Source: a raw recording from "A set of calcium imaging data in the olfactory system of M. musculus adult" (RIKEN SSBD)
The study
In vivo two-photon GCaMP imaging of the adult mouse olfactory system (sensory neuron cell bodies, their axon terminals in glomeruli, and mitral/tufted cells), comparing activity during nasal airflow and during odors at several dilutions.

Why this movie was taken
It is one trial of a concentration series that includes guaiacol, acetophenone and blank trials. Here the odor is guaiacol 1:8100 (name and dilution inferred from the file label). The mouse is living and tracheotomized, with artificial sniffing, one cycle per 0.6 s (inferred). GCaMP3 (brighter when calcium rises) is in mitral/tufted cells of the olfactory bulb; that these are dendrites in glomeruli is inferred. Both panels show the same 505 x 24 µm strip, 0.66 µm per displayed pixel. Top: gray fluorescence, lightly smoothed. Bottom: dF/F against the mean of 48-53 s, blurred by 4 µm: black no change, red +30%, yellow +80%, white +150% or more, blue -25%, cyan -50%. Frames are 0.111 s apart, each the mean of 3 scans, covering 48.0-69.8 s of a 73 s recording. Stimulus times are not recorded; onset at about 55 s is inferred from other trials, and the offset is unknown. No motion or bleaching correction; detector offset not subtracted.

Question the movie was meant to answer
Does mitral/tufted cell fluorescence change around the inferred time of this odor dilution, and if so where, when and in which direction?

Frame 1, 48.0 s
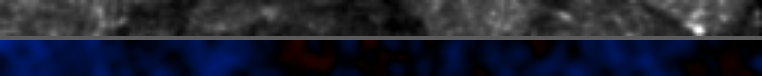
Mitral and tufted cells, the output neurons of the olfactory bulb, each send a primary dendrite into a glomerulus, where it receives glutamate from sensory axons that typically all express one receptor type. Periglomerular and short-axon cells shape this input, so an odor can excite some glomeruli and suppress others. The GCaMP3 here reports calcium in the mitral/tufted cells, which mostly follows their spiking and synaptic drive. The strip crosses about half a millimetre of tissue, and its brighter, mottled territories separated by darker gaps are probably the dendritic tufts of several neighbouring glomeruli. One small, very bright spot could be a densely labelled dendrite or a cell body.

Because the mouse is tracheotomized, artificial sniffs set the nasal airflow. Airflow alone can drive sensory neurons, partly through their mechanical sensitivity, so dilute guaiacol must act on top of a rhythmic background.

The cells are now in the pre-odor state, about 7 s before the inferred onset. Calcium signal sits slightly below its baseline mean across several territories, with one weak rise between them, and no glomerulus stands out as strongly active. These small deviations could reflect sniff phase, spontaneous activity, slight tissue movement or noise; one frame, a fraction of a 0.6 s cycle, cannot separate them.

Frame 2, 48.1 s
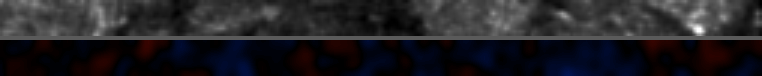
The mitral/tufted dendrites remain at rest, with no glomerulus strongly activated, but calcium is already moving together within one tuft. At one end of the strip, the tuft that was about 7% below its baseline mean returns to it within 0.11 s, and it does so across its whole area. The mid-strip territories stay slightly low, while patchy, weak rises appear near the bright spot at the other end.

A rise this quick is possible for GCaMP3 if a brief burst of spikes or sensory input arrives. The interval covers about a fifth of the artificial sniff cycle, so airflow-driven input shared by all the dendrites of one glomerulus is a plausible cause. Pixel noise would not lift the whole tuft by the same amount; a slight axial tissue shift could, and this one step cannot exclude it. Elsewhere the changes are small enough to be noise. That the dip lifted so quickly argues against reading it as sustained inhibition; it is better treated as part of the pre-odor fluctuation.

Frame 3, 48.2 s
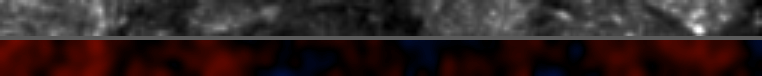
Calcium now rises weakly in mitral/tufted dendrites of several territories together, still about 7 s before the inferred odor onset, so guaiacol is an unlikely cause. The end tuft that was below its mean at 48.0 s and near it at 48.1 s is now above it through most of its area, by about 8% on average and up to about 12% in places. The neighbouring territory (about 5%) and the one around the bright spot (about 7%) also rise, while the middle of the strip stays near baseline, its earlier dip mostly gone.

This steady climb takes 0.22 s, about a third of a sniff cycle. Airflow-driven sensory input reaching several glomeruli at once is a plausible cause, with tufts differing in sensitivity. Tissue movement from the animal's own breathing or pulse could also brighten separate territories together. Recurrence every 0.6 s would favour a sniff-linked cause.

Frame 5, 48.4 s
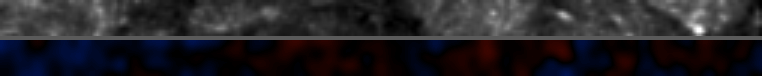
The weak, shared rise in the mitral/tufted dendrites collapses, leaving no tuft durably active before the odor. It persists to 48.3 s, already weaker in the end tuft but still broad around the bright spot. Within the next 0.11 s the end tuft falls to roughly 4% below its mean and the bright-spot territory returns near baseline, while mid-strip territories keep faint, patchy rises.

The end tuft has lost only about 12 percentage points in 0.22 s. GCaMP3 follows such a swing plausibly: its fluorescence decays in about 0.2 s in beating heart cells (PMC4630588), so the speed does not require tissue movement. Dropping below the baseline mean is not a true undershoot either, because that mean includes the peaks. Input that arrives with airflow and wanes between sniffs therefore remains a good explanation, although slight axial movement of the tissue cannot be excluded. The end tuft is still falling, so its full cycle has not yet been seen and one swing cannot establish a rhythm.

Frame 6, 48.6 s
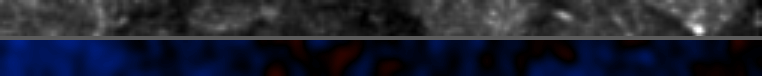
The mitral/tufted dendrites slip further below their mean, and the dip now reaches most territories. The end tuft is deepest, roughly 9% low throughout; its neighbour is about 4% low, the territories toward the bright spot are slightly low, and only small, faint rises remain between them. Guaiacol has presumably not arrived, so this is background fluctuation, not odor-evoked inhibition.

The end tuft's low-to-low interval, from 48.0 s, is now about 0.55 s, compatible with the 0.6 s sniff. Airflow-driven input that peaks and wanes with each sniff would produce it. The fall of about 17 percentage points within 0.33 s is quick but within reach of GCaMP3. Tissue movement paced by the same airflow could dim many territories together, so the rhythm alone does not separate the two causes. A repeat peak near 48.8 s would support the sniff-paced reading.

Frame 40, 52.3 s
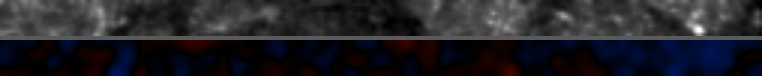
The mitral/tufted dendrites remain in the pre-odor state, paced by a weak rhythm with no lasting activation. Since 48.6 s the end tuft has risen and fallen about every 0.6 s without a break, at the artificial sniff rate. Its peaks are only about 5-9% above its mean and its troughs about 9% below; around 52 s it goes from +5% at 51.9 s to -9% at 52.2 s and back to its mean at 52.3 s. The neighbouring tuft and the two territories toward the bright spot share the rhythm, whereas the mid-strip tuft follows it weakly and the dim tissue between them hardly at all.

Sniff-paced sensory input is the best explanation: glomeruli typically differ in how strongly airflow drives them, and bulbar neurons lock to sniffing without odor (PMC7378796). Slight lateral shift of the tissue at this rate is far too small to cause it. Axial movement cannot be excluded, but in acetophenone trials of this series the same end tuft loses most of its rhythm while it is suppressed and regains it afterward, as neural drive would and movement would not.

The dendrites around the bright spot stay mostly at or below their mean in this last cycle. So far this is a small, slow wander that precedes the odor.

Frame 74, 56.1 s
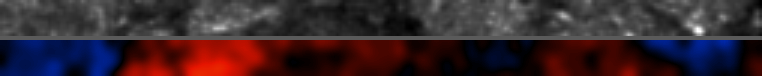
Mitral/tufted cells of different glomeruli now change in opposite directions, within about 0.5 s of the inferred onset, as expected if the stimulus excites some and suppresses others. The tuft beside the end tuft pulses to about +14% at 55.5 s and +23% at 56.1 s, higher in its brightest parts, falling to about +3% between. That 0.6 s spacing fits sensory input arriving with each artificial sniff. The dim tissue on its far side rises too, to about 5-7%.

The end tuft drops from about 55.1 s. It still follows the sniff, but around a lower level, from about 3-8% below its mean at its peaks to 16% below at its trough. The bright-spot dendrites are suppressed as well: up to 54.9 s they kept pulsing to about +8% around their mean, so the slight dip near 52 s had lifted; then they fall to about 6-10% low and their rhythm shrinks.

Lateral inhibition by periglomerular or short-axon cells could produce this, but so could less sensory input. In imaging of both signals, suppressed mitral/tufted calcium was nearly always matched by reduced glutamate input (PMC8059884). Focus change is less likely, because opposite changes begin together at glomerular borders. A blank trial of this series shows a similar pairing of excitation beside the end tuft and bright-spot suppression about a second later, so these two need not be specific to guaiacol; this early end-tuft drop is not seen there.

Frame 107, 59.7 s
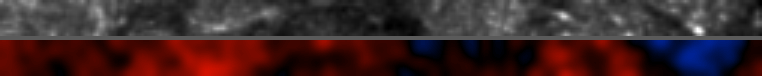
Mitral/tufted cells of the end glomerulus have escaped their suppression while the neighbouring glomerulus stays excited, about 4.5 s after the inferred onset. End-tuft peaks climb from about 8% below its mean at 56.1 s, through baseline near 57.2 s, to about +12% at 59.6 s, and its troughs lift to about -5%. Its suppression was therefore transient: adaptation of the inhibition, or recovering or growing sensory drive, could end it while the odor is probably still on.

The neighbouring tuft peaked at about +28% at 56.7 s and its sniff pulses have since declined slowly to about +16-18%, as adapting input would. Its pulses now peak about 0.1 s after those of the end tuft, whereas before the inferred onset the two were nearly in step. The tuft beside the bright-spot territory, weakly raised to about 10%, lags similarly. Odor-driven input arriving later in the sniff than airflow-driven input could cause such a shift; tissue movement alone would not readily do so, and the blank trial lacks it.

Dendrites around the bright spot stay low throughout, about 6-13%, with a weakened rhythm and an edge along a dark diagonal gap. That border, and a start near the inferred onset, point to suppression of one glomerulus rather than drift or bleaching. The blank trial shows similar dimming, so the cause may be stimulus delivery or residual odor rather than guaiacol.

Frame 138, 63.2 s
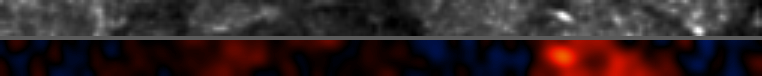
Mitral/tufted cells of one glomerulus have become strongly active, about 7-8 s after the inferred onset. The tuft beside the bright-spot territory built up slowly to sniff peaks of about 15-18% by 60.3-61.6 s, then jumped to about 32% at 62.1 s and 28% at 62.7 s, with its brightest parts above 40%. Its compact dendrite or cell body rose from about 22% to 40% at 61.6 s and 54-56% from 62.1 s. Between sniffs the tuft falls only to about 15%, so elevated calcium persists under the pulses. It is the only territory to surge, so a real calcium response is more likely than movement.

Other glomeruli change state at nearly the same time. The end tuft, which pulsed to about +15% at 60.2 s, falls back so that it runs from about its mean to 11% low from about 62.1 s. The bright-spot dendrites, about 9% low since onset, regain their mean at their peaks by 62.1 s. The neighbour of the end tuft still pulses to 15-20% above baseline.

In acetophenone trials of this series, strong responses end at about 60.3-61.8 s, so the odor probably stopped just before this switch. Release from inhibition after odor offset, or late odor still clearing from the nose, could drive the surge; a slow response that facilitated over sniffs explains the gradual part better than the jump.

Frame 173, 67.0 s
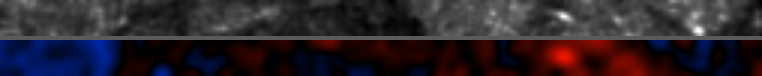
The late excitation beside the bright-spot territory is fading as calcium clears and drive to its mitral/tufted cells weakens. Its compact dendrite or cell body, still at about 53-54% at 63.3-63.9 s, now cycles from roughly +13% to +40%, and the tuft average from about +3% to +17%, breaking into two patches at the trough instead of staying raised throughout. Decline over several seconds, much longer than GCaMP3 decay, shows that drive was prolonged and tapered, but whether guaiacol or its removal started it remains open.

The excitation of the end tuft's neighbour also ends: its sniff peaks decline from about 16% at 63.4 s to 5% at 66.3 s, and it now swings about 4% either side of baseline. The end tuft falls to about 15% low and only regains baseline at its 66.8 s peak. A similar slow decline of this tuft occurs in the blank trial, so it need not be lasting guaiacol-evoked inhibition; weaker airflow drive, bleaching or focus drift could cause it.

The bright-spot dendrites now pulse to about 5% above their mean, so bleaching did not cause their earlier dimming.

End-tuft peaks keep to the 0.6 s sniff, so airflow continues to pace these cells after the strong responses have waned.

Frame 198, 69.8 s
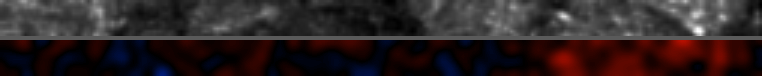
The mitral/tufted cells have nearly lost the late, sustained excitation, leaving mainly a rhythm shared by several glomeruli. The late-active tuft, about 7% above its mean at 69.2 s, falls slightly below it by 69.5-69.6 s. Its compact dendrite or cell body stays barely positive, then regains about +17% at 69.8 s. The prolonged drive has therefore probably ended, whether it was a slow guaiacol response, offset rebound or spontaneous activity.

The end tuft, its neighbour and the bright-spot territory dim together at 69.6 s, then rebound within 0.22 s. Their peaks are again nearly in step, as they were before the odor, so the extra delay of the neighbouring tuft during its excitation has gone. High phases at 69.2 and 69.8 s match the artificial sniff.

The bright-spot dendrites rise above their mean, with pulses to about 13% and 10% at 68.1 and 68.6 s and 8% at 69.8 s, so their suppression was reversible and may have been followed by a small rebound.

The end tuft still peaks only near baseline, lower than at 48.2 s. The blank trial shows the same late decline in this tuft, which points to weaker airflow drive, bleaching or slow focus drift rather than residual guaiacol-evoked inhibition.

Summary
Mitral/tufted cells receive sensory input in glomeruli, where local interneurons shape it; GCaMP3 follows their calcium. Before the inferred onset at about 55 s, most tufts rose and fell by less than about 10% with each 0.6 s artificial sniff. Then the end tuft fell, to as much as 16% low, and the bright-spot dendrites dropped to about 6-13% low with a weaker rhythm. The tuft beside the end tuft pulsed upward from 55.4 s, reached about 28% at 56.7 s and declined to baseline by about 66 s. The end tuft regained its mean by about 58 s and overshot to +15% peaks at 60.2 s. The tuft beside the bright-spot territory rose slowly, then jumped at 61.6-62.1 s to sniff peaks of 28-32%, with 54-56% in its compact dendrite or cell body. At about the same time the end tuft fell back and the bright-spot dendrites recovered. The late excitation had nearly gone by 69.5 s.

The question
Yes, fluorescence changes around the inferred time, in both directions and by glomerulus; attribution to guaiacol is partial. Increases: the end tuft's neighbour (55.4 to about 66 s) and the tuft beside the bright-spot territory (weak from about 56-58 s, strong 61.6-64 s). Decreases: the end tuft (about 55.1-57.5 s) and the bright-spot dendrites (about 55.3-62 s). In the blank trial the neighbour is also excited, from about 56.5 to 62.5 s, and the bright-spot dendrites are also suppressed, so those two may reflect airflow or valve changes, or residual odor. The blank lacks the early end-tuft drop, and the late-active tuft is suppressed there instead of rising. These two, with the neighbour's earlier onset, are the better candidates for guaiacol effects. One blank and one guaiacol trial, without recorded stimulus times, cannot settle it.

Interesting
1. One glomerulus surged 6-7 s after onset. Strong acetophenone responses in this series end at about 60.3-61.8 s, so the jump probably follows odor offset. Its slow early rise suits facilitating glutamate input, known in other bulbs (PMC8059884); the jump suits release from inhibition. The surge is well measured, its cause is not. Repeats with recorded valve times and imaging of sensory terminals would test it.

2. The sniff rhythm is probably neural. In acetophenone trials the end tuft's rhythm falls from about 14% of its mean to 2-5% while it is suppressed, then returns, and lateral movement at 0.6 s is negligible. Confidence is fairly high; pausing the airflow and imaging a calcium-insensitive marker would settle it.

3. During excitation the neighbour's pulses came about 0.1 s later than the end tuft's, against about 0.01 s before, and returned near step by 66-70 s. The blank shows no such shift, although its neighbour is excited too. Odor input may therefore shift a glomerulus's timing within the sniff. Confidence is moderate, from one trial; repeats with sniff phase recorded would test it.

